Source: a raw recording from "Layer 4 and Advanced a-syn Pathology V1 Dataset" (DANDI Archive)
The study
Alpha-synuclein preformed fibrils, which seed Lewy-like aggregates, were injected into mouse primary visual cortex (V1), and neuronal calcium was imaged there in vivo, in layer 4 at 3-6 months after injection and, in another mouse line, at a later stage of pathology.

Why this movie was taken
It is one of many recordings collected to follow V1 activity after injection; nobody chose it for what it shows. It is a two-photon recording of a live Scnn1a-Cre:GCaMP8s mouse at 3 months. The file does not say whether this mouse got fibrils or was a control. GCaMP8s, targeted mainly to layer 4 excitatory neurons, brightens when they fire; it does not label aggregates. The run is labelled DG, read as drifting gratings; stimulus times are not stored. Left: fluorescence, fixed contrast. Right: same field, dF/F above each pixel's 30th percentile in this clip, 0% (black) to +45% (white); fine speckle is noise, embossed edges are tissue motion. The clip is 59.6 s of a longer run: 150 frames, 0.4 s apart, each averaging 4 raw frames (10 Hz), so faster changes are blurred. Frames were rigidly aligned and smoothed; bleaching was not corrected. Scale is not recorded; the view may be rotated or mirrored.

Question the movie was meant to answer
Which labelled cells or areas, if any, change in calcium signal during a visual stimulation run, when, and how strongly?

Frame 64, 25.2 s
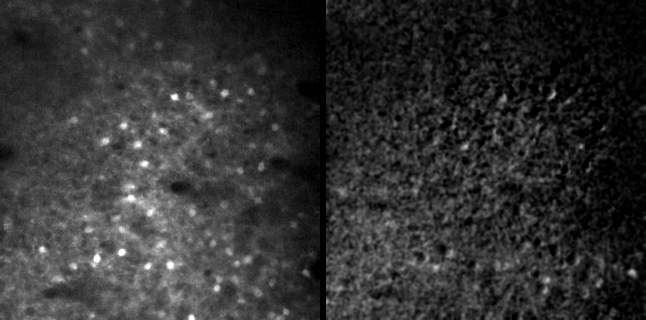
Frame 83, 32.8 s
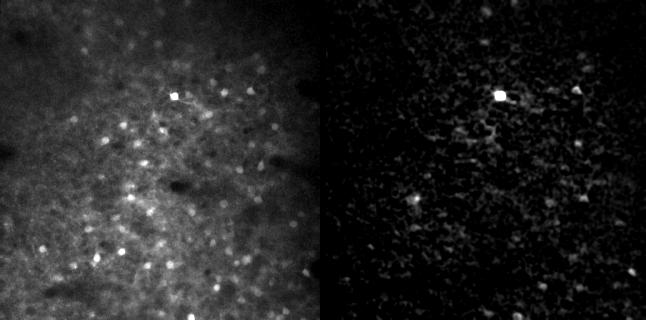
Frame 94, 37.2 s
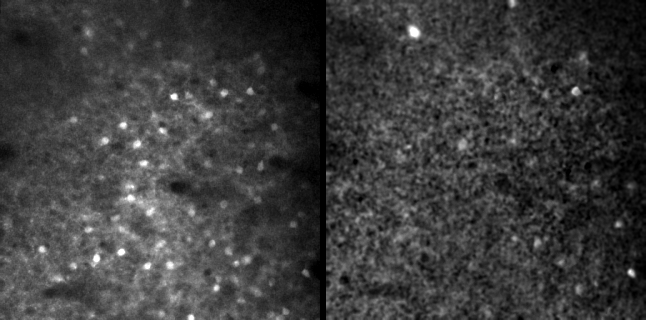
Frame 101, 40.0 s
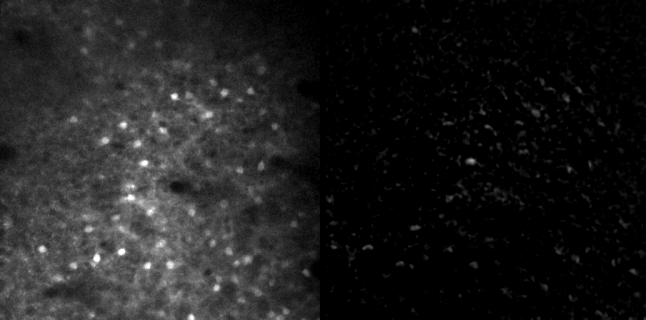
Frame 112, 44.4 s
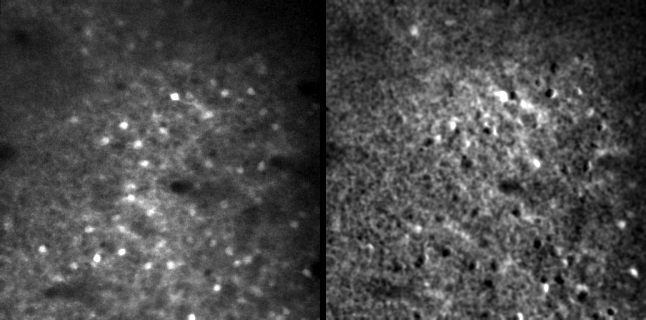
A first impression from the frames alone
A spot smaller than a soma lights at the same place and the same part of the 4 s cycle. Frames: a tiny compact dF/F spot appears at one position at 18.4 and 54.4 s, and more faintly at 34.0 and 42.4 s. It is clearly smaller than active somata. All four times fall within about 0.4 s of the same point in the 4 s cycle, close to the rhythmic upper right cell's phase. None of the notes mention it. Knowledge: boutons, spines and dendrites cut in cross-section can carry local calcium signals. Inference: it may be a stimulus-locked neurite or synaptic element, or the tip of an out-of-plane soma. It appears in about half of the contact-sheet frames at that phase, so sampling bias is possible.

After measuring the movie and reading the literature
A tiny flickering spot in visual cortex
A spot about half as wide as a nerve cell body flashes six times in a minute at one place in mouse visual cortex, five times at the same point of a 4-second rhythm, but the whole field shares that rhythm and about 30 similar spots lie in the same view.

The timing part of this finding came out weak. The first reader saw a tiny point light four times at one part of a 4 s cycle. Reading all 150 frames gives six strong events: five at phase 2.0-2.4 s, one (48.8 s) elsewhere, in 5 of 15 cycles. Four of the five in-phase events are those the reader selected. Chance would give such clustering in about 0.4 of the 26 comparable spots in the field. The ring of tissue around the spot and the whole field peak at the same phase. After fitted neuropil removal, phase preference is significant over all cycles (p 0.004-0.015) but not without the reader's cycles (p 0.29-0.40), a low-powered test without its own positive control. Plain annulus subtraction gives a held-out p of about 0.015, as it does for known cells, but probably under-corrects.

The spot itself is there. All four named frames show a rise within 1-2 px of one point, by 19-33% of baseline. In 6 of 6 strong events it is within the top 0.7% of neighbouring pixels. It is about 3.7 by 2.7 px wide against 6-7 px for most clear somata. Sideways motion and focus proxies explain 4% of its variance, and all six events survive their removal; true depth movement was not measured.

It is not unusual. A blind search finds 32 compact recurrent spots here against 4 in sign-flipped data, this one ranking fifth, and an excess in 5 of 5 other movies. The likeliest source is a neurite, a varicosity or the cap of an out-of-plane soma (inference). No soma partner was found, and these cannot be separated without a z-stack.

Could processing have made it? Frames average four raw frames and are smoothed, so event shape and duration are blurred, and the width is an upper limit. The dF/F display exaggerates dim pixels, but the spot is also in the fluorescence panel. Averaging cannot create a recurring fixed point. An alias of a faster rhythm behind the 4 s period is not excluded, though 4.0 s recurs among the top periods of all five other movies. The one-minute excerpt leaves only 15 cycles.

Whether 4 s is the stimulus cycle, whether the spot is tuned, and whether fibrils matter are untested: no stimulus times or treatment are stored. The exact spot could not be found again in the mouse's other movies. The nearest paper opened, PMC6971207, reports visually driven dendritic neuropil signals in the same layer and mouse line; what remains here is one visible example. The source paper was not found.

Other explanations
Tests needed to separate 1-3 (z-stack, raw 10 Hz data, stimulus order) cannot be run here.
1) Cap of an out-of-plane soma, about 0.3 (within the best explanation). For: dense somata. Against: half a soma's width, no soma outline in the median image.
2) Dendrite cross-section of an imaged soma, about 0.2 (within). Against: no pixel elsewhere correlates above 0.44 and no line leads to a soma; noise leaves it open.
3) Bouton, varicosity or isolated neurite, about 0.35 (within). For: size; events in 5 of 15 cycles would fit a changing grating, which is untestable without stimulus order.
4) Neuropil leak alone, about 0.05. For: shared phase. Against: events survive regression, z up to 5.2.
5) Motion, focus change or noise, about 0.07. For: bright somata near the spot show displacement dipoles in some event frames (e.g. 34.0 and 48.8 s). Against: R2 0.043 for motion and focus proxies. True z displacement is not measured.
6) Phase preference of its own beyond the field rhythm, about 0.2. For: 5 of 6 events, p 0.015 for one preselected spot. Against: about 0.4 expected among 26 spots; held-out regressed p 0.29-0.40.

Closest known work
Nearest opened: PMC6971207 (passages read). Same: Scnn1a-Cre layer 4 of V1, grating stimulation, visually driven neuropil calcium attributed to Cre-positive dendrites. Differs: one-photon endoscopy, GCaMP6f, phase-reversing gratings, no synuclein; neuropil is pooled background regions. Left as new here: only one individually visible spot, with no new principle.
PMC6664352 (passages read): review; boutons, dendrites and spines carry calcium signals in vivo, and neuropil contaminates measurements. Differs: general, not this tissue.
PMC8643497 (passages read): two-photon calcium imaging after fibril seeding. Differs: somatosensory layer 2/3, ROIs of cells, 9 months, no small-spot result in the passages read.
PMC8918919 and PMC13476559 (not opened, abstracts): tuned thalamic axons or boutons. Differs: thalamic origin.

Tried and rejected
Motion and focus as source: R2 0.029 and 0.043. Event-phase concentration of seven 1:1-subtracted peaks: R 0.54, p 0.11, against phase locking; 13 weaker peaks, R 0.38, p 0.15. Phase variance with neuropil regression is exceeded by 8.8% of nearby pixels; the phase contrast is exceeded by 0.02% in all cycles but 11% without the reader's cycles. The phase profiles of the two halves of the clip correlate only 0.40. Concentration rule of at least 80% of events in one 0.8 s window (5 or more events): 0 of 26 spots in this movie pass, including this one at 5 of 7 under that detector. First blind search too permissive and its isolation filter excluded this spot; replaced. Registration to the mouse's other movies failed. Partner soma: none convincing. The upper-right cell has similar peak phase (2.0 s) but r=0.04 with the spot. Checks failed on imports.

